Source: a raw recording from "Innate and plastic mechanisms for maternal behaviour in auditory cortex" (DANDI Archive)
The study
Mouse pups away from the nest emit distress calls, and virgin females can learn to retrieve them while co-housed with a mother and litter. The authors imaged calcium in excitatory or inhibitory neurons of female auditory cortex during pure tones, pup calls and calls morphed in tempo, to ask how much sensitivity to calls is innate and how experience and oxytocin shape it.

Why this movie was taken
It belongs to the group co-housed while slowed calls were played, recorded before co-housing and after retrieval began; this is an after-retrieval session. Calls with changed inter-syllable intervals were played during imaging; sound times are not stored. In vivo two-photon imaging of excitatory neurons; a cell brightens as calcium rises with firing. The indicator is not named. One grey panel, single channel; scale not recorded. About 3.9 frames per second; 232 frames, 0 to 59.14 s, cut from raw frames 141-374 of 1620. Three-frame running mean (0.8 s) and slight smoothing blur brief events; contrast is fixed (gamma 0.7). No motion or bleaching correction, so shifts or slow dimming may not be neural. The picture may be rotated or mirrored.

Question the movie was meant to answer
Do excitatory neurons change brightness while morphed calls are played, and if so which cells, when and for how long?

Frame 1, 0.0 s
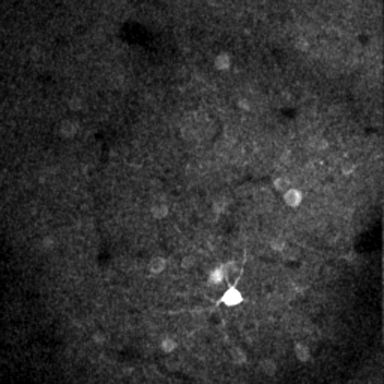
Excitatory neurons of a female mouse's auditory cortex sit here in a dense mesh of dendrites and axons, taking input from thalamus and neighbouring cortical cells while local inhibitory neurons limit their firing. Spikes open voltage-gated calcium channels, so the indicator brightens with firing and then fades over the longer time calcium takes to be cleared and unbound. The experiment asks whether these cells, in a female that has begun retrieving pups, respond to calls whose syllable spacing has been altered.

At this moment most visible neurons appear quiet, their somata only slightly brighter than the diffuse neuropil. Several are rings, as expected when indicator fills the cytoplasm but is kept out of the nucleus. One neuron is different: its soma is saturated, with no dark nucleus visible, and its dendrites can be followed into the neuropil. It may be firing strongly, but heavy indicator expression, perhaps with indicator in the nucleus or poor calcium control, is at least as likely; saturation could also hide further rises in its soma. A blurred bright cell beside it probably lies partly out of focus. Unlabelled dark gaps are probably blood vessels. One frame cannot separate resting brightness from activity, so this serves as the baseline.

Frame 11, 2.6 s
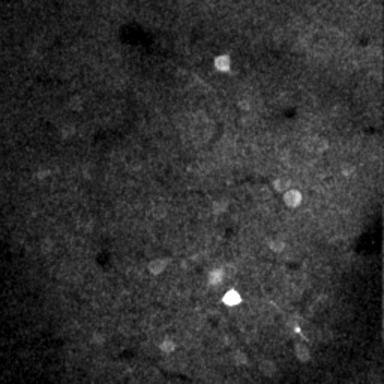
The saturated neuron is most likely clearing calcium after a burst that began before or at the start of the recording. Its dendrites stay bright to about 0.5 s and are nearly gone by 1.3 s, while the saturated area of its soma is widest at 0.3–0.5 s and then shrinks by about a quarter by 2.6 s. Thin dendrites have more membrane per volume, so pumps can empty them sooner than the soma. The blurred cell beside it dims over the same interval. The tissue drifts only slightly sideways and most other somata keep their brightness and outline, so a change of depth is not needed to explain these fades. Recent firing is therefore a better account of the first frame's saturation than fixed overexpression alone, although heavy expression may still add to it.

A neuron far from the saturated cell, with an angular soma, brightens in two steps, near 1.3 s and again by 2.6 s, as expected if two groups of spikes let calcium in before the first had cleared. Among the lower cells, a thin process with a bright spot emerges from about 1.8 s, with no soma brightening beside it. It is probably a dendrite with a calcium rise, perhaps one running steeply through the plane. The first frame is a poor baseline for the saturated cell, which was not at rest.

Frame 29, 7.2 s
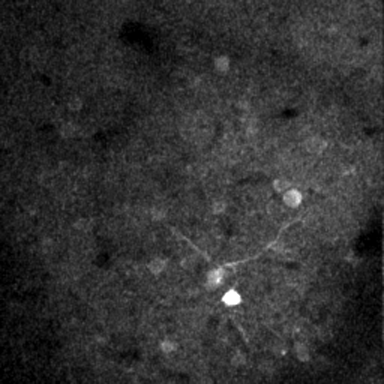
The blurred neuron beside the saturated cell has probably fired, sending spikes back into its dendrites, where they open calcium channels. One long branch appears at 6.9 s and a second by 7.2 s, both meeting at this soma, which brightens in the same frames and gains a bright spot. Soma and branches rising together make it the likeliest owner. The saturated neuron may have fired too: the saturated area of its soma, which had more than halved by 6.1 s, grows again from 6.4 s, and a process beneath it lights up at 7.2 s.

Earlier, a neuron up beyond the ringed pair brightens from about 4.9 s, with a dendrite that curves past a dark vessel-like gap, peaks near 6 s and fades by 7.2 s. Soma and dendrite rising together suggest a burst there too, while nearby somata hold their shapes.

Short segments also brighten without an obvious somatic rise. The spot seen at 2.6 s fades by about 4.1 s, while another appears at 3.3 s and is gone by 4.9 s; it lies where one of the blurred cell's branches later lights up, although that soma is dimming at the time. It could be local calcium entry in that dendrite, or another neurite crossing it. The distant angular neuron dims over about 3 s, as expected when calcium clears. Without sound times, none of this can be tied to a call.

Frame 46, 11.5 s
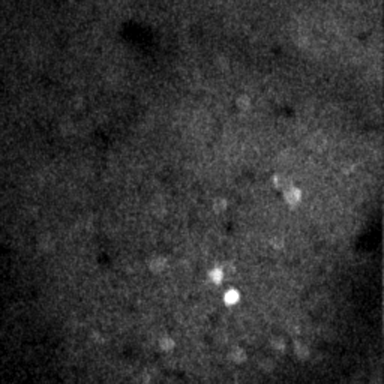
The blurred neuron reaches its calcium peak and then begins to clear it. Its soma keeps brightening to about 8.4 s, after its two long branches have begun to fade, so the branches are most likely its own. The longer branch dims first at its far end, leaving a stub near the soma at about 9.2 s, as expected if thin distal dendrites clear calcium faster. The soma itself stays bright to about 9.5 s before it dims.

The saturated neuron probably fired at nearly the same time. Between 7.9 and 8.4 s its soma looks broader, with short stubs at its corners, and its saturated area is about twice that at 6.1 s before it shrinks again. The process beneath it, with a bright spot at its far end, fades over the same seconds and may be its dendrite. Close timing in two neighbours could come from shared input, but one coincidence proves little.

Near 9.2 s a spot brightens among the lower cells, at the place that lit up at 2.6 s, with a thin process again leading to it. The same dendritic site has therefore probably been active twice. Another spot, far away, lights up at 10.0 s and is probably a local dendritic or axonal event.

Between 10.8 and 11.5 s the tissue shifts in depth: the saturated soma becomes round, the ringed neuron changes outline, the distant neuron nearly vanishes and another emerges. These last changes should not be read as firing.

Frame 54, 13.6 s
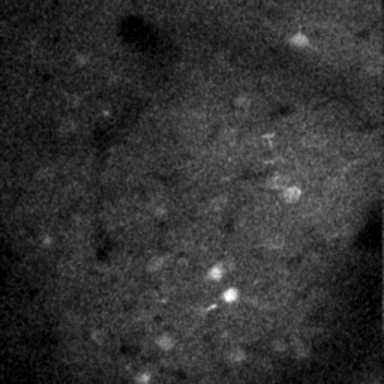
A neuron in the far corner, a long way from the saturated cell, has probably fired a burst. It is barely visible at 11.5 s and only a little brighter at 11.8 s, yet by 12.3 s its soma and two dendrites are bright. Spikes opening calcium channels in soma and dendrites would explain a rise within about half a second. The fade through 13.6 s fits calcium clearance, with the dendrites fading more completely than the soma. The tissue was already displaced when this began, so part of the rise and fade could be refocusing, but that alone would not be expected to light one soma and its branches so much more than the cells around it.

The displacement grows from about 13 s. The saturated soma, which has been losing calcium since about 8 s, now dims enough to show structure, and the ringed neuron's neighbour loses its outline. The small forked process appearing above that pair changes shape between frames, so it is probably a dendrite entering the plane, perhaps also active. A process beside the saturated neuron brightens from 12.3 s, while that soma keeps dimming. A local calcium rise is possible, but its later lengthening may be refocusing.

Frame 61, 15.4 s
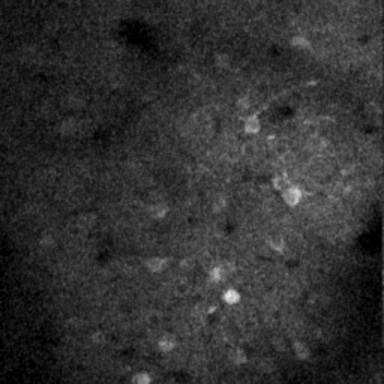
The neuron up beyond the ringed pair that brightened near 5–6 s has probably fired again, about 10 s later. Its soma is indistinct at 14.8 s, appears at 15.1 s and is brighter at 15.4 s, along with the long dendrite curving past the dark vessel-like gap. Spikes invading that dendrite and opening calcium channels would explain soma and branch rising together within about half a second. Nearby cells largely keep their shapes over those frames, so refocusing alone is less likely. A separate strand and a spot near the former fork also brighten, but their owners are unclear.

The earlier change is mostly a depth shift: between 13.6 and 14.8 s the ringed neuron's neighbour gains a clear ring, and the forked process shrinks to two spots that fade in turn, as if a dendrite were cut at changing levels.

The corner neuron that probably burst at 12.3 s keeps dimming, consistent with calcium clearance, although its flattened outline suggests it also left focus. The two events, about 3 s apart, involve different cells; no sound times link either to a call.

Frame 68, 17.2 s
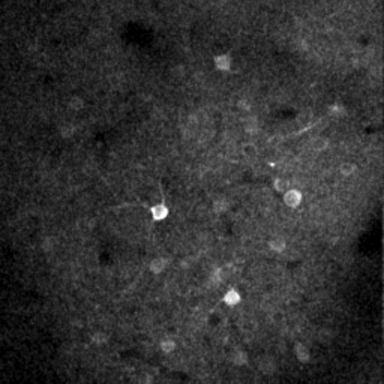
A third neuron, on the far side of the field from the ringed pair, has probably fired the strongest burst so far. It stays dim through 16.6 s, then by 16.9 s its soma and two dendrites are bright, and they brighten further by 17.2 s. Its nucleus stays darker than the saturated cytoplasm, as expected when spikes let calcium into a cell whose indicator is kept out of the nucleus. Depth movement is not excluded, but nearby somata change far less.

The angular neuron beyond the pair, bright once before at 2.6 s, reappears by 16.4 s and brightens to 16.9 s. Part of this is its return to focus, because the tissue is settling back over the same frames: the neuron that brightened at 15.4 s changes outline as it fades, and the pair's rings sharpen. The angular cell ends brighter than it was just before the tissue moved at 11 s, however, so it probably fired as well. The fade of the neuron active at 15.4 s mixes calcium clearance with refocusing.

The bright spot nearby gains a tail, then dims as a second brightens closer to the pair, probably a dendrite cut at successive levels. The oblique strand at 17.2 s could be active or newly in focus.

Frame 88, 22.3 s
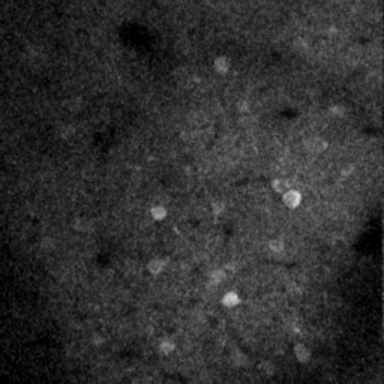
A neuron on the far side of the vessel-like gap from the curving-dendrite cell has probably fired a burst, and this resolves the oblique strand seen at 17.2 s: it is most likely this cell's active dendrite. By 17.9 s soma, thick straight dendrite and thinner processes brighten together, as expected when spikes spread into dendrites and open calcium channels. Nearby somata barely change, so refocusing alone fits poorly. The signal halves in about 2 s and the dendrite fades over 2–4 s, leaving only a faint soma at 22.3 s, consistent with calcium clearance.

The third neuron loses its dendritic signal by 17.9 s while its soma stays bright, then dims. At 20.5 s its soma and one dendrite brighten again, probably a weaker second burst about 3 s after the first, before it fades once more. Its later rounder outline suggests some defocus too.

The spot among the lower somata lights up again, from about 17.4 to 20.5 s, with its thin tail. It is the site that was active at 2.6 and 9.2 s, so a chance refocusing is unlikely; repeated calcium entry in one dendrite fits better, perhaps of a cell whose soma lies out of the plane. Two distant processes near the far corner also brighten around 21.5 s. Without sound times, none of these can be assigned to a call.

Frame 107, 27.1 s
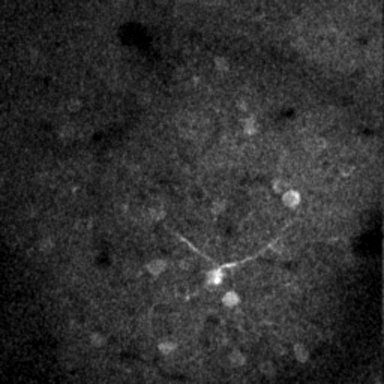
The blurred neuron beside the formerly saturated cell has probably fired a strong burst. At 26.4 s its soma is slightly brighter, with faint strands beside it; by 27.1 s the soma and two long dendrites are bright, as expected when spikes spread into dendrites and open calcium channels. Nearby somata hold their shapes, so refocusing alone fits poorly. The branches follow the same paths as at 7.2 s, which supports their being this cell's dendrites. The formerly saturated soma, now dim enough to show a rise, does not brighten, so the two neighbours do not always fire together.

Earlier, the neuron with the dendrite curving past the vessel-like gap lights up at 25.1 s, peaks near 25.6 s and fades by 27.1 s, dendrite first. This is its third burst, again about 10 s after the last. Short processes near the ringed pair brighten at the same time, as do the two in the far corner that lit up at 21.5 s, ownership unclear. A distant spot at 23.6 s lies where one was seen at 10.0 s, so one small dendritic or axonal site has probably been active twice.

The third neuron keeps dimming, consistent with calcium clearance. Different cells are again active at different moments, and none can be tied to a call.

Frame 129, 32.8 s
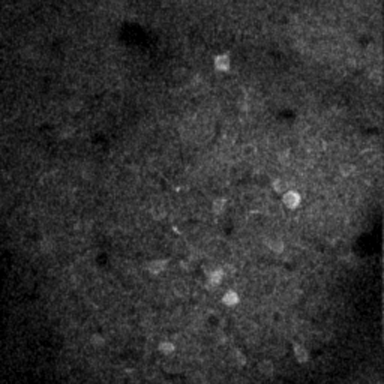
The blurred neuron is recovering from its burst, probably as pumps and exchangers clear the calcium that entered with its spikes. Its two long dendrites are dark by 28.2 s except for a stub at the soma, which is nearly gone by 28.9 s, while the soma fades over 4–5 s. Thin dendrites have more membrane per volume, so they can clear calcium faster. A bright point in the soma lasts until about 30.0 s, perhaps the base of a dendrite running through the plane.

The angular neuron beyond the ringed pair, active at 2.6 and 16.4–16.9 s, then probably fires again: it is faint through 31.7 s but clearly bright at 32.8 s. The tissue is steady here, so refocusing is unlikely to explain it. Two spots and a short process appear in the same frame. One spot lies along the blurred cell's dendrite, at the very place that lit up at 3.3 s, and again its soma does not rise. Recurrence at one point favours a local calcium event, in that dendrite or in another neurite crossing it, over a dendrite drifting into focus.

Another spot, far from these cells, brightens at 28.2 s and fades by 30.0 s, and the recurrent site among the lower cells glows weakly near 29.2 s. Both are probably calcium rises in dendrites or axons.

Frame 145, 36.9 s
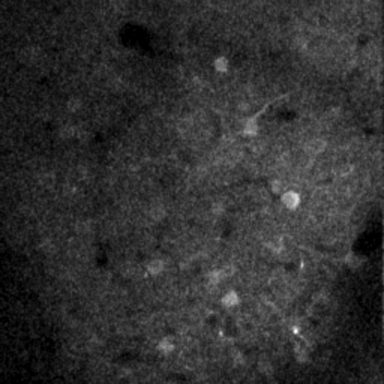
The neuron with the curving dendrite has probably fired again, in two steps. Its soma brightens from about 35.6 s and holds, then surges at 36.9 s, when its dendrite can be followed past the vessel-like gap, as expected when further spikes invade the dendrite and open calcium channels. Its bursts now begin near 5.1, 14.9, 25.1 and 35.8 s. Such even spacing of about 10 s suggests repeated sound or a slow rhythm more than chance, but without sound times these cannot be separated.

A neuron beside the large dark gap at the field's edge brightens at 36.9 s together with a dendrite, so it has probably fired at nearly the same time. Three spots also light up among the lower cells. The brightest is the site active at 2.6, 9.2 and 17.4–20.5 s, with a tail toward a soma that does not brighten, so a repeatedly active dendrite is likelier than a depth shift.

The angular neuron that brightened at 32.8 s stays bright to about 34.1 s, then dims by 35.6 s, consistent with calcium clearance. The spots and short process seen at 32.8 s fade within about 1–1.5 s, while another small spot brightens near 33.5 s and again at 35.6 s, perhaps one dendritic or axonal site active twice.

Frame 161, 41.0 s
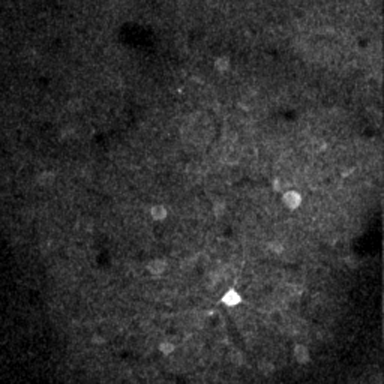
The formerly saturated neuron has probably fired a strong burst. Its soma holds a steady, moderate brightness through 40.2 s, then saturates by 41.0 s as a thin dendrite lights up past the blurred neuron and a short process with a bright spot appears on its other side. Spikes opening calcium channels in soma and dendrites would explain this. The soma had nearly the same angular outline at 40.2 s, so refocusing alone fits poorly. Its strong rise from a moderate level shows that it can change with activity, so recent firing remains the best explanation for its saturation at the start.

The curving-dendrite neuron loses its dendrite, then most of its soma signal by 38.1 s, and the one beside the large gap fades too, consistent with calcium clearance. Among the lower cells, the bright spot gains a long curved process at 37.1 s, with a fainter branch on its other side; both are gone by 38.1 s and the spot fades over about 2 s. Branches meeting at a spot suggest a dendritic trunk running through the plane, so its owner may be a cell lying deeper or shallower, firing as a whole. The third neuron brightens gradually from about 39.4 s and is a clear ring by 41.0 s. The tissue is steady, so weak firing is likelier than refocusing.

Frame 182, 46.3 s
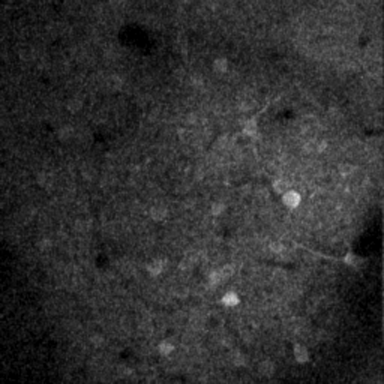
The blurred neuron has probably fired another strong burst, about 1 s or less after its neighbour's. By 42.0 s its soma, a bright point in it and two long dendrites light up much as at 27.1 s, as expected when spikes spread into dendrites. The dendrites are nearly gone by 43.5 s, while the soma fades over about 4 s. Shared input could explain the close timing, but so could chance. The saturated neuron stays near saturation until about 43 s, then dims, consistent with calcium clearance.

At 46.3 s two other neurons are bright with their dendrites: the one beside the large dark gap, rising since about 45 s, and the cell with the curving dendrite. These two were also bright together at 36.9 s. The curving-dendrite cell has now begun bursts near 5.1, 14.9, 25.1, 35.8 and 45.8 s, so its spacing of 9.7–10.8 s spans five events. Regular sound is one explanation, but a slow internal rhythm remains possible without sound times.

The third neuron peaks near 41.5 s, again near 43.0 s, and fades by 46.3 s while most neighbours hold their shapes. Two peaks in a steady field suggest two small groups of spikes, each followed by calcium clearance.

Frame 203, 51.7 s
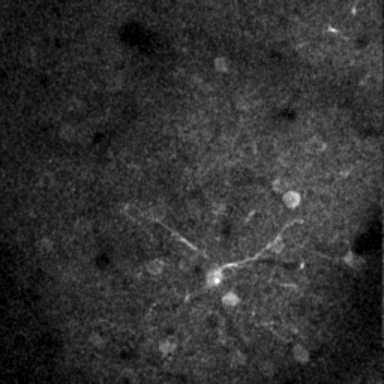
The blurred neuron has probably fired another strong burst. Its soma, the bright point within it and the same two long dendrites light up between 50.7 and 51.7 s, as at 27.1 and 42.0 s, as expected when spikes spread into the dendrites and open calcium channels. The bright round neuron of the ringed pair holds its shape, so refocusing alone fits poorly. A smaller rise at 48.1 s, with a faint strand, may have been a few spikes. The formerly saturated neighbour does not rise this time, which weakens the shared-input idea from 46.3 s. The blurred cell's strong bursts come about 15 and then 10 s apart, with no obvious fixed rhythm.

Short segments around it also brighten, perhaps its other branches or separate local events. In the far corner, the two processes that lit up at 21.5 and 25.3 s do so again at 49.9 s, vanish by 50.7 s and return brighter, perhaps branches of one out-of-plane cell active twice.

The curving-dendrite neuron fades by 48.1 s. The one beside the large gap loses its dendrite by 47.1 s, then at 51.7 s its soma is as bright as at 46.3 s and its dendrite shows again, so it has probably fired a second time, now alongside the blurred neuron rather than the curving-dendrite cell.

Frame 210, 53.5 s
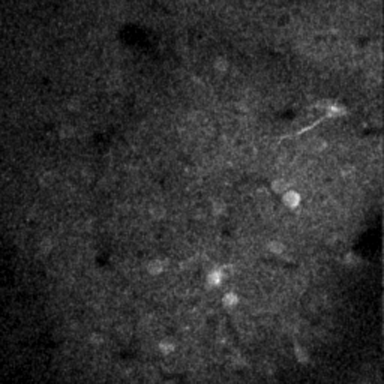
The neuron with the thick, straight dendrite, on the far side of the vessel-like gap, has probably begun a second burst about 36 s after its first at 17.2–17.9 s. Nothing of it stands out at 53.0 s; its dendrite appears at 53.3 s with only a haze at the soma, and both are bright by 53.5 s, as expected when spikes open calcium channels throughout the cell. The dendrite's slight lead may only mean that it lies better in focus. The ringed pair holds its shape, so a depth shift alone fits poorly. This is not the curving-dendrite cell across the gap, which stays dark, so it does not break that cell's spacing of about 10 s.

The blurred neuron is clearing calcium: its long dendrites fade from 52.2 s and are reduced to a stub by 53.0 s, while its soma remains bright. Nearby short segments fade alongside them, making it likelier that some are its branches. The far processes also fade, and the neuron beside the large gap dims. A lower soma becomes elongated, probably through local refocusing.

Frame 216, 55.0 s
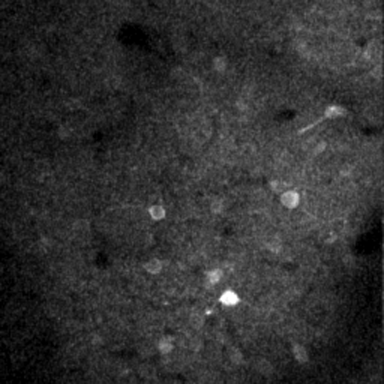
The formerly saturated neuron has probably fired another strong burst, about 13 s after the one at 41.0 s. Its soma is moderate at 53.8 s, far brighter at 54.0 s and saturated from 54.3 s, while the ringed pair barely changes; calcium entering with spikes explains this better than refocusing. A faint strand links it toward the blurred neuron at 54.3–54.5 s. A spot on its other side brightens only at 54.8–55.0 s, where one also lit up with the 41.0 s burst, so it is probably this cell's dendrite, filling with calcium later or coming better into focus. The blurred neuron keeps dimming after its earlier burst, so the two neighbours again lack a fixed time relation.

At 55.0 s the third neuron, last active at 41–43 s, becomes a bright ring with a thin dendrite. It was barely visible at 54.8 s, so it has probably just fired; its nucleus stays dark because indicator is largely excluded. It follows the straight-dendrite neuron by about 2 s, whereas at 17 s the two rose within about 1 s of each other, third neuron first.

The straight-dendrite neuron is clearing calcium: its dendrite dims and shortens from the far end, although slight refocusing may contribute.

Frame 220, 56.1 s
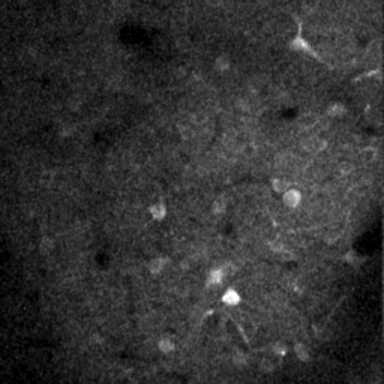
The neuron in the far corner that burst at 12.3 s has probably fired again. Only haze marks its place at 55.0 s; by 55.3 s its soma edge and thin branches emerge while nearby somata hold their shapes, and by 55.8 s the soma and the same two dendrites are bright, as expected when spikes open calcium channels throughout the cell. A separate process nearby brightens from about 55.6 s, owner unclear.

The tissue shifts slightly from about 55 s and changes depth by about 55.6 s. The formerly saturated neuron changes from a broad diamond to a rounded triangle, its side spot stretches into a tail, and an oblique dendrite appears below it. That dendrite, with a spot at its far end, also lit up at 7.2–8.4 s, so it may be active as well as newly in focus. The third neuron, which lit as a sharp ring at 55.0 s, loses its outline, so its dimming mixes calcium clearance with refocusing. The blurred neuron's slight rise and bright point, without long dendrites, could be a few spikes or the same shift.

The straight-dendrite neuron keeps dimming, soma and dendrite together, mostly consistent with clearance since it begins before the shift.

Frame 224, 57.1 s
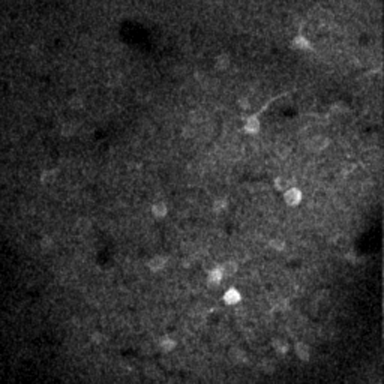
The neuron whose dendrite curves past the vessel-like gap has probably fired again. Only a faint strand marks it at 56.3 s, but soma and dendrite stand out by 56.6 s and the soma is brightest at 57.1 s, as expected when spikes open calcium channels throughout the cell. It is the sixth burst of this cell, after those beginning near 5.1, 14.9, 25.1, 35.8 and 45.8 s, so every interval falls between 9.7 and 10.8 s. Chance is a poor explanation for such even spacing. Regular sound or an internal rhythm could produce it, but sound times are missing.

A small depth shift may contribute to its brightness, because the ringed pair's dimmer member regains its ring, but would not account for the timing of the earlier bursts. The corner neuron loses most of its dendritic signal while its soma dims more slowly, consistent with calcium clearance. Processes below the formerly saturated neuron fade while its soma stays near saturation, through faster dendritic clearance or loss of focus.

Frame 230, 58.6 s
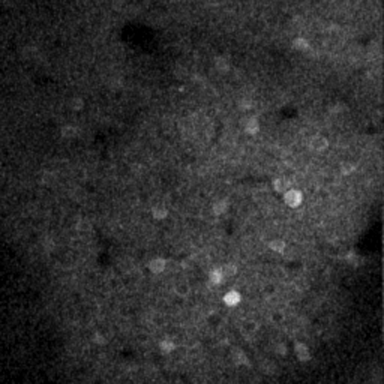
Several neurons are now clearing calcium together, and no soma in the field shows a convincing new burst. The neuron by the vessel-like gap loses its curving dendrite, shortened by 58.1 s and gone by 58.6 s, while its soma dims but remains visible. This is the order expected if thin dendrites clear calcium faster. The corner neuron fades further, and the formerly saturated neuron begins to dim as its side spot disappears.

A fine process lights up at 57.9–58.1 s between a small triangular soma and the neuron beside the large gap, then fades by 58.6 s. It is probably a dendrite of the latter, active at 46.3 s, but that soma rises only slightly, so a weak response or a dendrite crossing the plane is possible.

A small depth shift contributes: the triangular cell changes outline, and dark discs with faint rims appear among the lower cells, probably quiet neurons whose nuclei exclude indicator. Some of the fading may therefore be refocusing.

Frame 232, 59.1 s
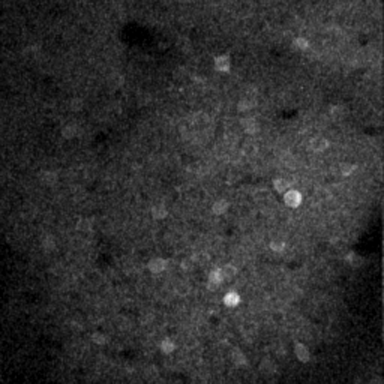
The angular neuron far beyond the ringed pair may have just begun firing again. Only haze marks its soma through 58.9 s, but at 59.1 s it is a bright, four-cornered cell with a slightly darker centre, as expected if calcium rises in cytoplasm around a nucleus that largely excludes the indicator. It is the cell that was bright at 2.6, 16.4–16.9 and 32.8 s, and a step of this size within one frame resembles its start at 32.8 s. Its corners are probably dendrite bases, but no dendrite lights up. The recording ends on this single bright frame, so its decay cannot be tested.

A depth shift is a real alternative: in the same frame the formerly saturated soma becomes rounder and the dark discs among the lower cells lose their rims. The curving-dendrite neuron keeps dimming from 58.9 s, which fits calcium clearance plus some defocus.

Over the minute, different excitatory neurons probably fired at different moments, and most of the clearly active ones did so more than once. Only the curving-dendrite cell kept an even spacing, of about 10 s. Without sound times none of these responses can be assigned to the morphed calls.

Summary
Auditory cortical excitatory neurons turn synaptic input into spikes. Spikes open calcium channels in soma and dendrites, the indicator brightens, and calcium clearance over seconds dims it again. In this movie a small set of neurons probably fired sparse bursts, most of them more than once. The neuron saturated at 0.0 s was already clearing calcium from a burst, probably fired again near 8 s, then surged at 41.0 and 54.0 s. Its blurred neighbour burst at 7.2, 27.1, 42.0 and 51.7 s. The neuron with a dendrite curving past the vessel-like gap began bursts near 5.1, 14.9, 25.1, 35.8, 45.8 and 56.6 s. The third neuron fired at 16.9 and 20.5 s, weakly at 41–43 s, and at 55.0 s; the straight-dendrite neuron at 17.9 and 53.5 s; the corner neuron at 12.3 and 55.8 s; the angular neuron at 2.6, about 16.7 and 32.8 s, perhaps also 59.1 s; and the neuron beside the large gap at 36.9, 46.3 and 51.7 s. Dendrites usually darkened before somata, as expected if thin processes clear calcium faster. The tissue was displaced mainly from about 11 to 17 s and, less, from 55 s on; events there are partly confounded by refocusing.

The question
The movie answers this partly. Some excitatory neurons do change brightness: somata and dendrites rise together within about 0.5–1 s and typically lose half their rise in about 1.3–2.3 s, or about 3 s in the saturated cell. The clearest cases are the third and straight-dendrite neurons at 17–18 s, the blurred neuron at 7.2, 27.1, 42.0 and 51.7 s, its neighbour at 41.0 and 54.0 s, and the curving-dendrite neuron throughout. Most visible somata showed no convincing burst, and the bright ringed neuron was steady. Sound times are missing, so no rise can be assigned to a particular call. The curving-dendrite neuron is the best candidate for a sound response because of its timing; the others look the same as spontaneous firing. One session cannot show an effect of co-housing or learning.

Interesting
First, the curving-dendrite neuron probably follows an external clock. Its six bursts here are 9.7–10.8 s apart. The same cell can be recognised in another recording from the same mouse after retrieval began, where it burst six more times. Counted from the start of each raw recording, all 12 onsets fall within 0–3 frames of one grid of 40 frames (10.2 s), which an internal rhythm would hardly keep across separate recordings. In a baseline recording with ordinary pup calls the 40-frame period again fits best, but only about half its bursts sit on the grid. No other cell tested kept to the grid. Repeated sound presentation is the likeliest clock, with fairly high confidence in the locking and moderate confidence that sound is the cause. Aligning its full trace to sound times, including silent trials, would test this; the baseline result means it need not reflect learning.

Second, the corner, third and straight-dendrite neurons were active between 12 and 18 s and again between 53 and 56 s, close to the two periods when the tissue moved. Movement or arousal of the animal might drive them; the third neuron's weak firing at 41–43 s in still tissue argues against a strict link. The saturated and blurred neighbours were also close in time near 7–8 and 41–42 s, but their overall relation is no stronger than chance allows. Confidence is low. Recording movement and pupil size, with depth-corrected imaging, would test it.

Third, some small sites brightened repeatedly without a visible somatic rise. One among the lower cells lit at 2.6, 9.2, 18.4, 29.2 and 37.4 s, with branches meeting at it, and is probably a dendritic trunk of an out-of-plane cell. Another, on the path of the blurred neuron's dendrite, lit at 3.3 and 32.8 s while that soma was dimming, so it could be local dendritic calcium entry or a crossing neurite. Confidence is moderate that these are calcium events and low on their source. Fast multi-plane imaging with a calcium-independent structural marker would decide.

